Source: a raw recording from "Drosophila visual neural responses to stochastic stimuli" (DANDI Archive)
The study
The authors alter ion channel expression in single cell types of the fly motion-detection circuit and ask how the timing of excitatory and inhibitory inputs sets the speed tuning of direction-selective T4 (light edges) and T5 (dark edges) cells. T4 receives excitation from Mi1 and Tm3 and inhibition from Mi4 and CT1.

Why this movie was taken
It is one recording of many, across manipulations and controls, and was not chosen for what it shows; it may be uneventful. A living female Drosophila with RNAi against the calcium channel cacophony in Mi4 is imaged by two-photon microscopy (930 nm) in the optic lobe. T4 and T5 carry GCaMP6f, brighter when calcium rises. Left: fluorescence, fixed contrast. Right: dF/F against each pixel's 25th percentile in this clip, -47.7% (black) to +573.8% (white), dim pixels damped. The clip covers 0 to 59.69 s in 195 frames, each averaging 4 raw frames (raw 1-780 of 12762), timed at a stated 13 Hz (the series header's 3 Hz is taken as an error). Visual stimuli were used in the session, but those shown here are not stored. Scale unknown; orientation may be rotated or mirrored. Stored frames appear motion-corrected, so black margins and jumps can occur; stripes or uniform flicker are probably stray stimulus light. Bleaching is uncorrected.

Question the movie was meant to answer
Does T4/T5 fluorescence change during the clip, and if so where, when and for how long?

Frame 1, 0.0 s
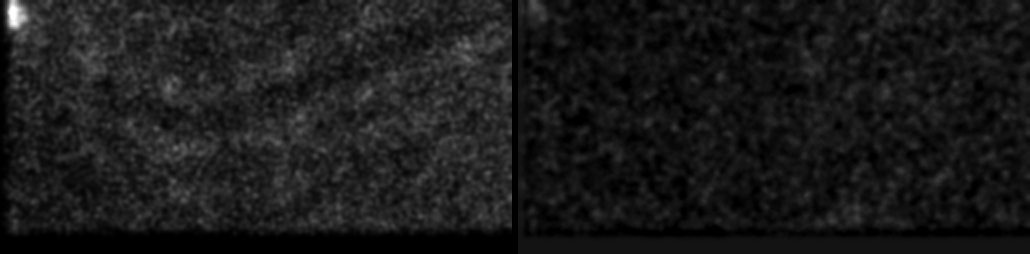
T4 and T5 are the fly's first strongly direction-selective neurons, and here their GCaMP6f reports calcium in the optic lobe. In other work, T4 dendrites in the medulla compare neighbouring points of the eye, with Mi1 and Tm3 providing fast excitation and Mi4 and CT1 inhibition offset in space and time. T5 does a similar computation for dark edges in the lobula, and both send axons to four lobula plate layers, one per preferred direction. Cacophony is the main presynaptic calcium channel for transmitter release, so knocking it down in Mi4 should weaken or reshape GABA release onto T4, potentially changing its speed tuning. T5 lacks major Mi4 input and should be less directly affected.

At this moment the labelled processes appear near rest: fluorescence is low across the neuropil, and dF/F shows only fine grain close to baseline, with no patch or layer clearly active. Faint oblique bands of stronger and weaker signal suggest layered T4/T5 neurites, possibly lobula plate layers, but the anatomy is too indistinct to assign. One compact corner structure is far brighter yet little above its own baseline, so its brightness probably reflects dense indicator or autofluorescence rather than a response. A single frame cannot reveal the knockdown's effect.

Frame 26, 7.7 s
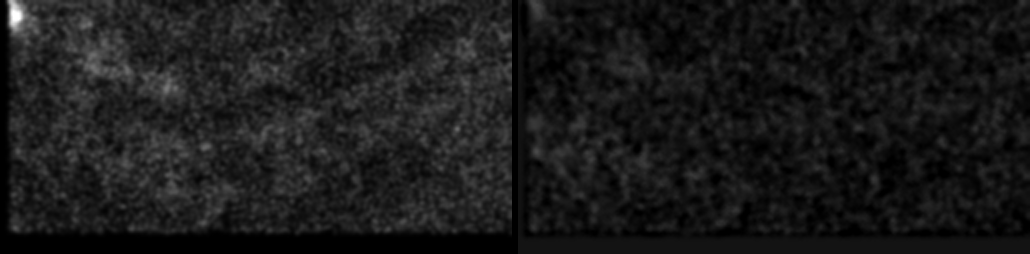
T4 and T5 stay close to resting calcium for most of this interval, apart from one weak local rise. In the band nearest the field's edge, a small site and a strand closer to the bright corner structure brighten from about 1.2 s. The small site peaks near 3.1 s, at roughly 60 percentage points of dF/F above its surroundings, and is back at rest by about 5 s. It does not travel, so it could be lingering calcium in a few neurites, or a slow focus change that brings them into view. Elsewhere the neurites resolve more clearly as two or more gently curved, roughly parallel bands separated by a dimmer gap. This fits layered neuropil, though it still cannot be matched to particular lobula plate layers.

By 7.7 s the neurites on the side nearest the corner structure are slightly brighter. A faint, diffuse dF/F rise appears there while the curved bands become less distinct. This could be weak calcium entry into a group of T4/T5 processes, but a small brain movement would look the same. Movement is plausible, because dF/F at the corner structure's edge switches on and off as it shifts at the border. A real response should persist or grow, then decay over GCaMP6f's sub-second to second timescale.

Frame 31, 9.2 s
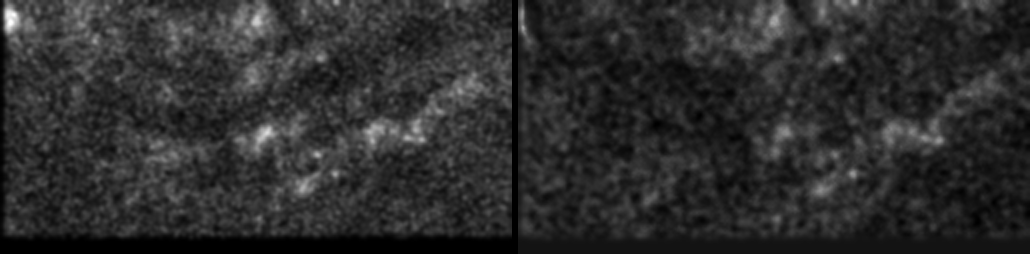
T4/T5 neurites now show a clear calcium response that travels along the neuropil across several bands. A bright patch appears at 8.0 s midway along the curved middle band. Activity then recruits puncta lower down and farther from the corner structure, reaching a cluster far along the separate lower band by 8.9-9.2 s, while the middle-band patch passes its peak and the side nearest the corner fades. The bands beyond the dim gap and near the field's edge also brighten at about the same distance along the neuropil as the first patch.

Because T4/T5 arrays are retinotopic, the likeliest cause is an edge crossing the eye and driving neighbouring columns in turn. Background light also begins to rise evenly over the whole field as the response starts, and dim and bright tissue gain alike, so this is probably stray stimulus light rather than calcium. A display growing brighter suggests a moving light edge, which T4 rather than T5 would signal. That remains an inference, because the stimulus is not recorded.

The faint rise at 7.7 s was probably the start of this sweep. The corner structure still shifts slightly, but rigid movement would not recruit puncta one after another. The response does not reveal the effect of Mi4 knockdown.

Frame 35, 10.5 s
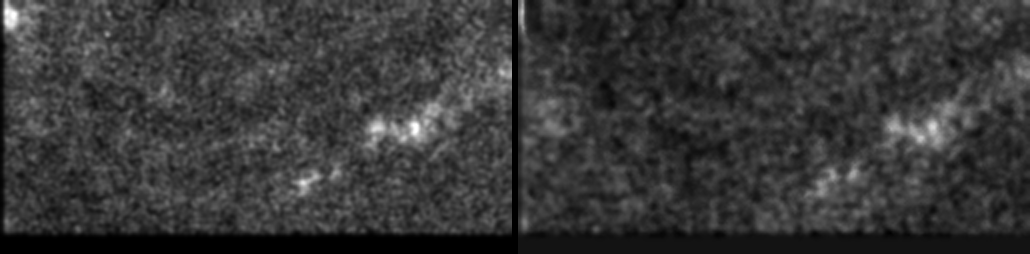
The T4/T5 response is now concentrating at the far part of the lower band as earlier-recruited neurites return toward rest. The middle-band patch and the band near the field's edge fade by about 9.8-10.2 s, a decay compatible with calcium clearance and GCaMP6f kinetics once their drive ends. The far cluster instead brightens to a peak near 9.8 s and is still active at 10.5 s. A smaller neighbouring cluster peaks around 9.5-9.8 s, then weakens.

Fainter activity extends past the far cluster to the field border, so the sweep is still moving outward. This ordered handover favours a stimulus moving across retinotopic columns, and the even background keeps brightening, as it would while a light edge fills the display. The far cluster's staying active for over a second suggests continuing or repeated input, rather than indicator decay alone. Weakened Mi4 inhibition could prolong T4 responses, but without the stimulus or a matched control this duration cannot be attributed to the knockdown. A faint rise nearest the corner structure at 10.5 s is too weak to call a new sweep.

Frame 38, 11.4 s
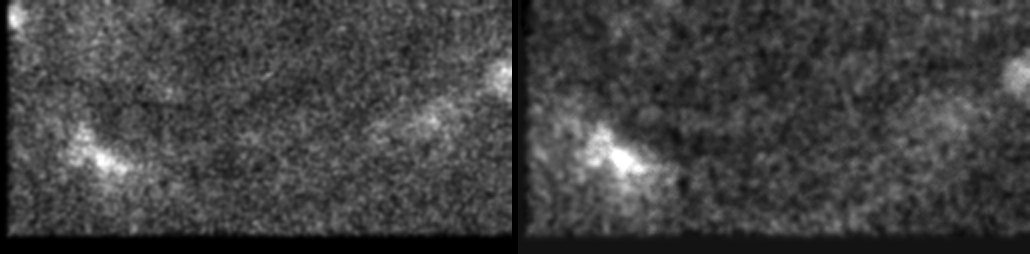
A second group of T4/T5 neurites is now activated in sequence at the end of the neuropil nearest the corner structure, so the faint rise at 10.5 s, which I called too weak, was probably its onset. Calcium there rises diffusely at 10.8 s and breaks into intense puncta by 11.1 s. By 11.4 s the peak has moved toward mid-band, with the first-recruited neurites already dimming. That handover within about 0.6 s implies brief, local drive to successive columns rather than a rise across the whole population.

Meanwhile the far cluster decays to a diffuse remnant and its smaller neighbour is nearly silent, while neurites at the field border brighten, so the earlier sweep is probably leaving the field. Two active zones at once suggest successive edges or a repeating pattern, though different stimuli or lobula plate layers remain possible. The far cluster's decay also shows that its prolonged activity was transient, which still says nothing specific about Mi4 knockdown.

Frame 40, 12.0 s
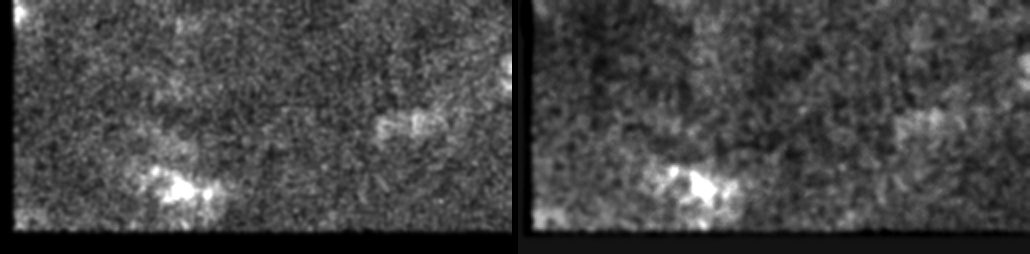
T4/T5 neurites continue to hand activity along the lower band, with calcium peaking progressively farther from the corner structure. By 11.7 s the first-recruited neurites have shrunk to a thin trailing strand while the leading end forms an intense, hooked chain of processes. By 12.0 s that strand is nearly silent and the response is concentrated in brighter clumps close to mid-band. Tissue shifts slightly in the same direction, but far less than the activity advances. Calcium in each group therefore falls within a few hundred milliseconds, fitting brief input to successive retinotopic columns.

This repeats the direction of the first sweep, making successive edges or a moving pattern more likely, though the stimulus is unknown. At the far cluster, the remnant tightens into a weak patch on its mid-band side, perhaps residual calcium or slight refocusing. The border neurites dim partly because the shift carries them out of the field, so their decline is not clear evidence that the earlier sweep has ended.

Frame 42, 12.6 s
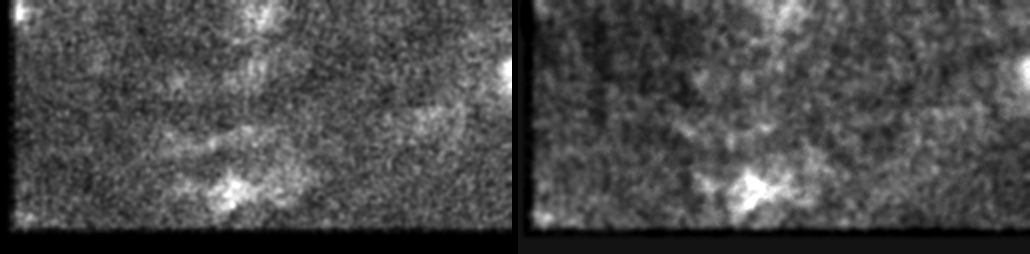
T4/T5 neurites pass the second wave farther along the lower band while parallel bands become active beside it. At 12.3 s the previously bright clump shares the response with a newly intense one farther from the corner structure. By 12.6 s the first has nearly faded, the second is past its peak, and diffuse activity extends ahead, again fitting brief drive to successive columns.

Above it, a small patch in the adjacent strand at 12.3 s becomes a faint, longer strand, a weaker band appears beyond that, and the band near the field's edge brightens strongly. These responses roughly align across the neuropil, so several layers probably represent the same part of the eye; they may be lobula plate layers. Uneven strength could reflect direction preference, although slight refocusing may also be revealing the fainter strands. Weaker Mi4 inhibition could broaden responses across layers, but this needs a control.

The old far cluster fades to a diffuse haze. Border neurites brighten again, through renewed calcium or tissue shift.

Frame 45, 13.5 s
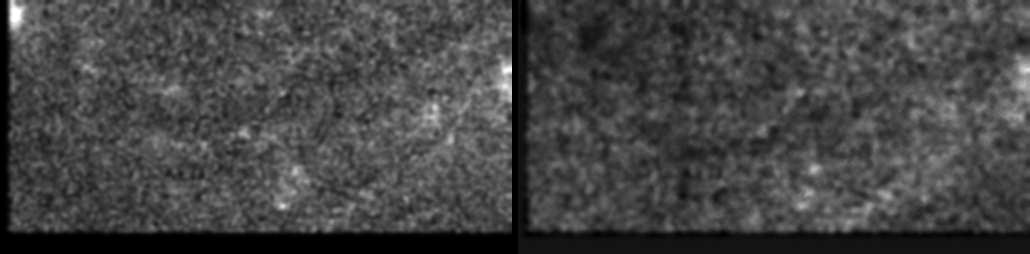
The second T4/T5 wave makes one more step along the lower band, then dies away largely in place. By 12.9 s the earlier clump has nearly emptied of signal and calcium peaks in a hooked group of puncta farther from the corner structure, while compact puncta light up in the adjacent strand. The same puncta then dim without clear displacement, leaving faint remnants by 13.5 s, and the adjacent strand and the band near the field's edge also fade. This fits falling calcium and GCaMP6f decay after input ends, rather than tissue sliding away, although a change of focal depth could contribute.

Unlike the first sweep, this one does not strongly recruit the far cluster; only weak, diffuse signal lies ahead. The moving stimulus probably stopped, changed or weakened, though its identity is unknown. Border neurites peak around 12.9 s, then weaken, so their renewed activity was also transient. This quick decline shows no lasting activation, but cannot test the Mi4 knockdown without a control.

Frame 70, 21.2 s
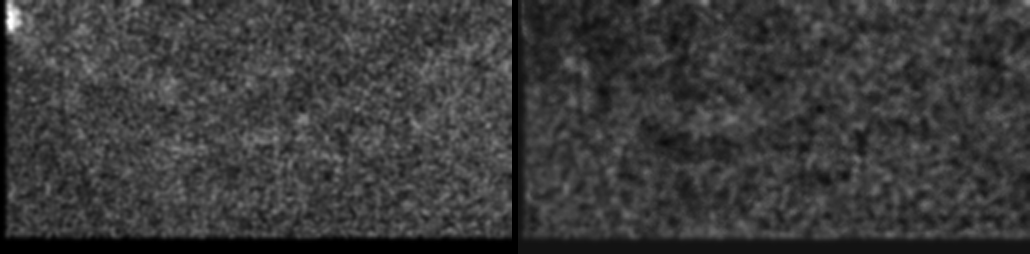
T4/T5 neurites return to rest and stay there, ending the response episode that began near 8 s. By 14.8 s the last active puncta of the lower band have merged into background, but neurites at the field border still carry raised calcium along an oblique strand, which fades by about 15.5 s. Its persistence for over two seconds after the 12.9 s peak is long for GCaMP6f decay alone, so those neurites probably received further input, and the second wave may have continued weakly to the border rather than stopping mid-band.

From 16.0 s until about 21 s no patch or layer rises above its surroundings. The whole field sits near +100% dF/F, but evenly, so this is a pedestal of stray light rather than tonic calcium. The display therefore probably stayed bright, and T4/T5 ignored it: a steady light with no moving edge is an ineffective stimulus for these cells. The light only starts to fall just before 21.2 s.

The return of every local site to rest shows no persistent excitation of T4/T5 despite the Mi4 knockdown, but does not show whether inhibition during motion is altered.

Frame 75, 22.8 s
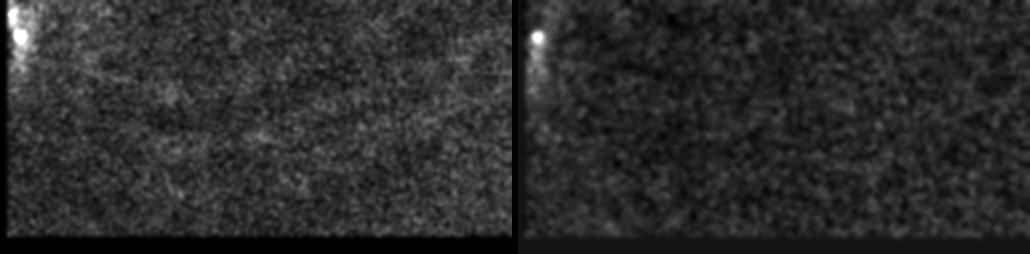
T4/T5 neurites across the main bands stay at rest, but a compact site beside the corner structure brightens abruptly at 22.8 s. It shows no build-up through 22.5 s, then an intense spot appears with a fainter tail running along the field border. The original corner structure stays in place and the faint mid-field neurites barely move, so a sideways shift alone explains this poorly. A local calcium rise in T4/T5 processes at this end of the neuropil is therefore likely, although a small focus change could also bring a bright process into view, and the bands do become slightly clearer from 22.2 s.

Earlier sweeps ran away from this end, so this could be the first columns responding to a new stimulus; spread into the lower band would support that. The background dims evenly, probably because stray stimulus light fell, which hints that the display changed. One isolated site says nothing about Mi4 knockdown.

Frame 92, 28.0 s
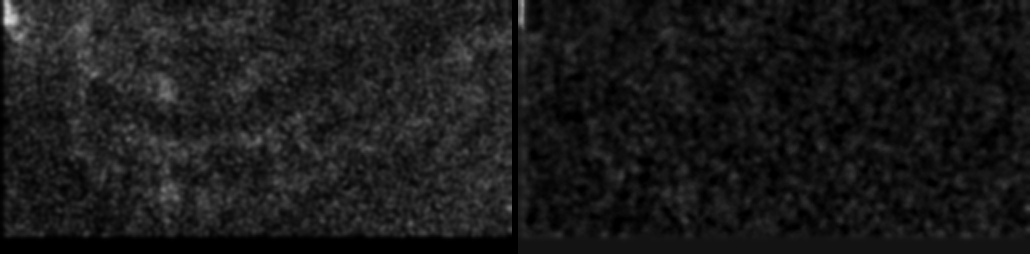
T4/T5 neurites carry a third travelling response, again moving away from the corner structure, but now while the even background light falls. A darkening display suggests a dark edge, so T5 is the likelier source. By 23.7 s calcium rises in the lower band at the end nearest the corner. At 24.3-24.6 s this first patch is silent, while puncta farther along the band and a compact site in the band across the dim gap are bright together. By 25.2 s activity in both bands has advanced again. This shared progression fits layers representing the same part of the eye, probably lobula plate layers.

The curved middle band between them stays almost silent throughout, which suggests that layer does not prefer this direction, or this edge. The spread supports the 22.8 s site as an early response.

The main wave is over by about 26.2 s, but not every site is at rest. A few fixed sites, aligned across the lower band and the two bands beyond the gap, hold a weak rise until about 28 s, well below their sweep peaks. This may be lingering calcium after the dark edge, although a focus change cannot be excluded. The far cluster shows no response. In other work CT1, not Mi4, supplies the columnar inhibition to T5 (PMC6338461), so the Mi4 knockdown should affect a T5 response only indirectly.

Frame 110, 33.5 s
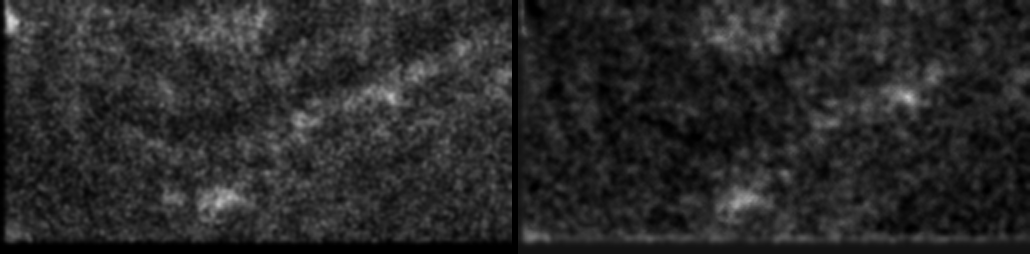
T4/T5 neurites stay near rest through about 32.0 s, then begin a fourth response with a different layout as the even background light rises again, probably another light edge. At 32.6 s calcium rises in an arched chain of puncta in the lower band and in two short strands of the band across the neuropil, roughly opposite it. By 33.5 s the peak in both bands lies farther from the corner structure and the first puncta have dimmed, repeating the earlier outward travel and again fitting layers that share one part of the eye.

What is new is an oblique strand, the far continuation of the curved middle band, which travels the other way. It is at rest at 32.6 s, lights near its far end at 32.9 s, and its peak steps steadily toward the corner structure by 33.5 s. Opposite travel in neighbouring bands at the same moment is not expected from one edge driving every layer alike. Layers with opposite preferred directions, each responding to its own edge or part of the display, would produce it. The resting strand was already faintly visible here, so focus change alone is unlikely. Without the stimulus or a control, none of this can be assigned to the Mi4 knockdown.

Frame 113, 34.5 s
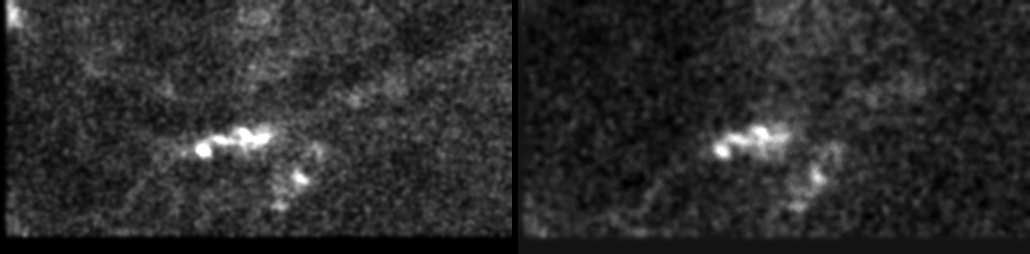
T4/T5 neurites switch the response between layers, so the lower band is no longer the main active site. At 33.8 s the first lower-band patch is fading while a strand beside the band across the neuropil brightens. By 34.2 s that patch is silent and puncta farther from the corner structure have lit up, continuing the usual direction of travel. A compact patch also appears in a strand between the two.

By 34.5 s this middle strand is an intense beaded chain that has grown back toward the corner structure, while the upper strand fades and the lower puncta stay in place. The beads are probably clustered terminals or varicosities. The backward growth could reflect a layer preferring another direction, or a second edge moving differently, but one step cannot settle it. Slight tissue movement cannot explain such a large local dF/F rise. The oblique strand also fades, so its activity was transient. Altered inhibition from Mi4 knockdown could change the balance between layers, but needs a control.

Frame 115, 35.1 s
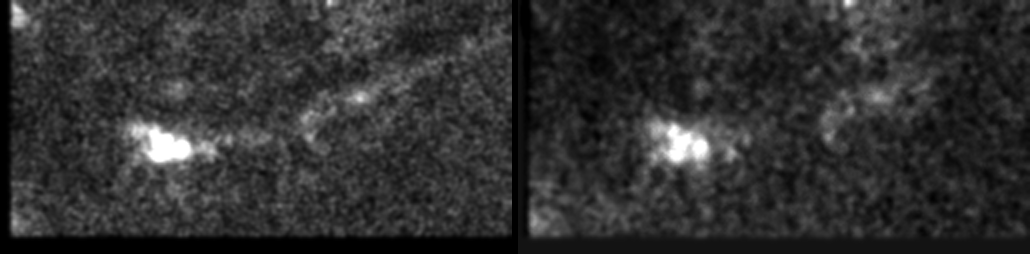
T4/T5 neurites in the middle strand carry calcium back toward the corner structure, opposite to the earlier lower-band sweeps. At 34.8 s the front of the beaded chain reaches new clumps at that end while its rear dims. By 35.1 s the peak has moved on again, leaving only a faint trail. The tissue shifts slightly the other way, so movement cannot produce this advance.

The lower-band puncta fade to a weak remnant at 34.8 s and are silent by 35.1 s. The part of this strand nearest the corner was silent in the third sweep and at most about half as strong in earlier ones, although its mid-band puncta did respond then. The simplest reading is a lobula plate layer that prefers the opposite direction to the lower band. A reversed stimulus could drive the switch, but outward and backward activity overlapped at 34.2-34.5 s, so two edges are also possible.

The oblique strand also regains weak activity, ending in a hooked process on the side nearer the chain. Resting signal links it to the chain, so both probably belong to one layer. Layers taking turns suggests direction selectivity survives at least partly despite Mi4 knockdown, but its sharpness needs a control.

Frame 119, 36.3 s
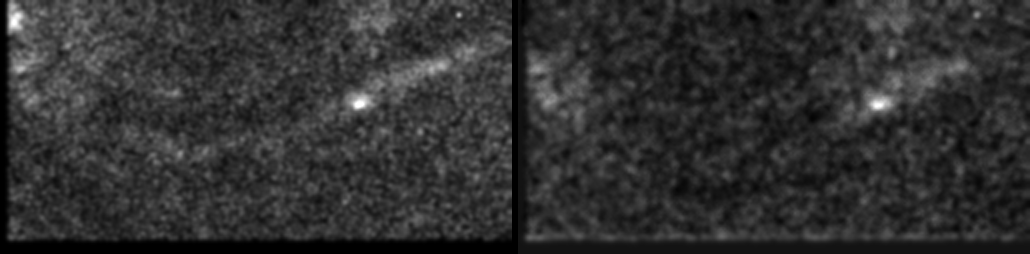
T4/T5 neurites carry the backward wave through to the end of the neuropil beside the corner structure, where it weakens. The peak moves to the chain's leading clumps at 35.4 s. By 35.7 s a new, dimmer patch nearer the corner structure shares the response with the fading chain. At 36.0 s diffuse activity peaks at the field border and has fallen by about half at 36.3 s. This ordered handover strengthens the case for motion across retinotopic columns in the opposite direction to the earlier sweeps. The weaker end may reflect fewer in-focus processes or falling drive.

The oblique strand behaves differently. Its hooked process fades by 36.0 s, while a compact site farther back stays in place and brightens, with raised calcium along the neurite beyond it. At 36.3 s the resting middle band is faintly traceable into this strand as one continuous curve, so both probably belong to one layer. Its activity has nevertheless shifted slightly away from the corner, against the wave. A following edge entering another part of the same retinotopic map is therefore likelier than one continuous sweep. The knockdown's contribution remains unresolved.

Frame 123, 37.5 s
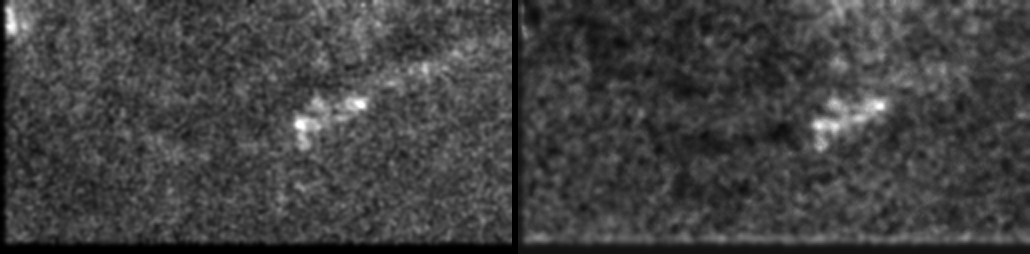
T4/T5 neurites of the oblique strand now hand calcium toward the corner structure, in the same backward direction as the wave that has just died out at that end. The compact site dips at 36.6 s as small puncta appear beside it, then brightens again as a beaded chain extends by 36.9 s. A hooked cluster lights up at the chain's front by 37.2 s and rivals the compact site by 37.5 s, while the neurite behind fades. The compact site does not move, so this is recruitment rather than tissue drift.

This directional spread favours the following-edge option I raised at 36.3 s, probably crossing the next columns of the same retinotopic layer. The even background light, level since about 35 s, rises again from 36.6 s as the chain extends, which also fits a further light edge and makes T4 the likelier source. The compact site has now stayed above half its peak for nearly 3 s while its neighbours change, suggesting continued or renewed input, or several overlapping terminals, rather than indicator decay alone. Weaker Mi4 inhibition could lengthen T4 responses, but slow motion would do the same.

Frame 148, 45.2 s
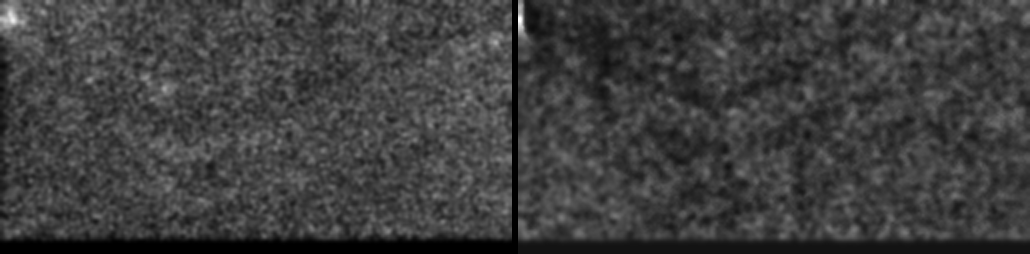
T4/T5 neurites of the oblique strand lose their calcium and the whole field returns to rest, ending the episode that began near 32.3 s. The hooked cluster peaks at 37.8 s and the compact site stays strong until 38.5 s. By 38.8 s both are much weaker but still in place, and by about 39.4 s neither is distinguishable from background. They dim in place, and no new puncta light up nearer the corner structure, so drive probably ended rather than passing to further columns. The compact site had then been above half its peak for about 4 s, far longer than GCaMP6f decay would explain, but its activity was still transient.

From 40.0 to 45.2 s no layer rises above its surroundings. The field as a whole sits near +100% dF/F, evenly, which is stray light from a display that probably stays bright rather than raised calcium. The faint bands and a small spot at 45.2 s do not exceed this pedestal, so they are probably resting neurites, and the corner structure's edge flash reflects tissue shift. As after the first episode, T4/T5 do not respond to steady light without motion. This recovery again argues against lasting excitation, but does not test Mi4's inhibition during motion.

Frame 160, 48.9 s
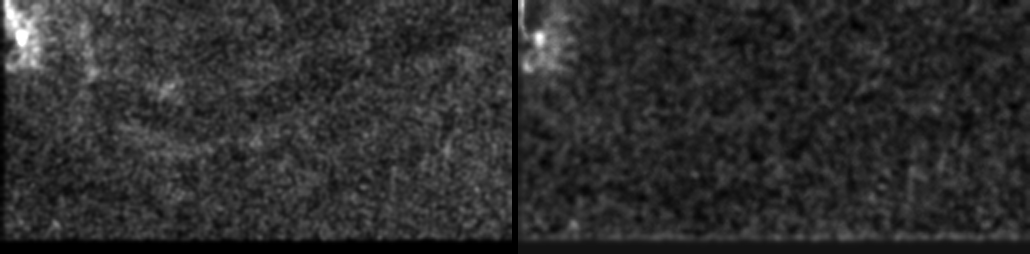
T4/T5 neurites carry a fifth response toward the corner structure, this time in the curved middle band and the band above it. After little clear activity at 45.8 s, puncta in both light up mid-field by 46.5 s. Both active zones step toward the corner through 47.7 s, merge into a diffuse group at that end by 48.3 s, and hand over to an intense site beside it by 48.9 s as the bands return near baseline.

The even background light falls during this sweep, so a dark edge is likely and T5 the likelier source. A thin process crossing below the middle band is also active, and its successor at 47.1 s lies nearer the corner structure. These are probably axons feeding neighbouring columns. The corner site, first active at 22.8 s, now completes a sweep, making calcium likelier than refocusing there.

The lower band, which carried the outward sweeps, stays silent apart from those processes, while the middle band was silent in the outward sweep of the third response. That exchange fits two lobula plate layers with opposite preferred directions. The band above responds both ways, so it may prefer a different axis or overlap other layers. T5 has no major Mi4 input, so this selectivity says little about the knockdown.

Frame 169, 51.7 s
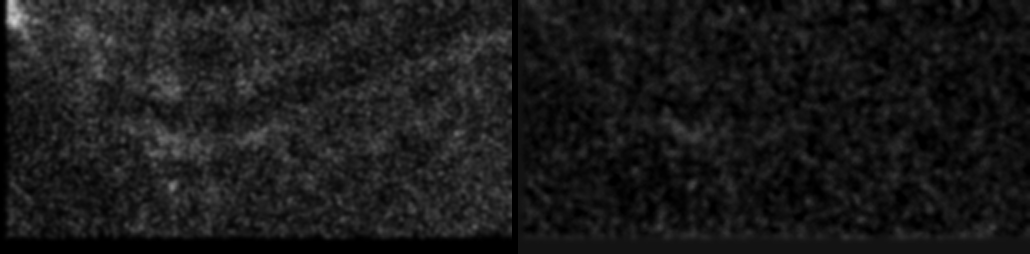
T4/T5 neurites finish the backward sweep at the site beside the corner structure and move back toward rest. This site stays bright at 49.2 s, is clearly weaker by 49.8 s and holds only a faint trace at 50.5 s, dimming in place without recruiting visible neighbours. A fall over about a second fits the end of input followed by calcium clearance and GCaMP6f decay, although the sweep may have continued into columns beyond the field.

The curved bands and mid-field puncta then stand out partly because background light falls, and most stay near baseline in dF/F. A compact site in the band above the middle one is an exception: it keeps a weak rise of some 25-60 percentage points above its surroundings through 51.7 s. The same site lingered after the third response, which also came as the light fell. Slow calcium clearance or weak continued drive after a dark edge would fit, though a repeated focus change could do the same.

At 51.7 s a short stretch of the middle band also rises slightly. It would need to grow or travel to count as a new response. Apart from these faint traces, the cells recover from the sweep, leaving the effect of Mi4 knockdown untested.

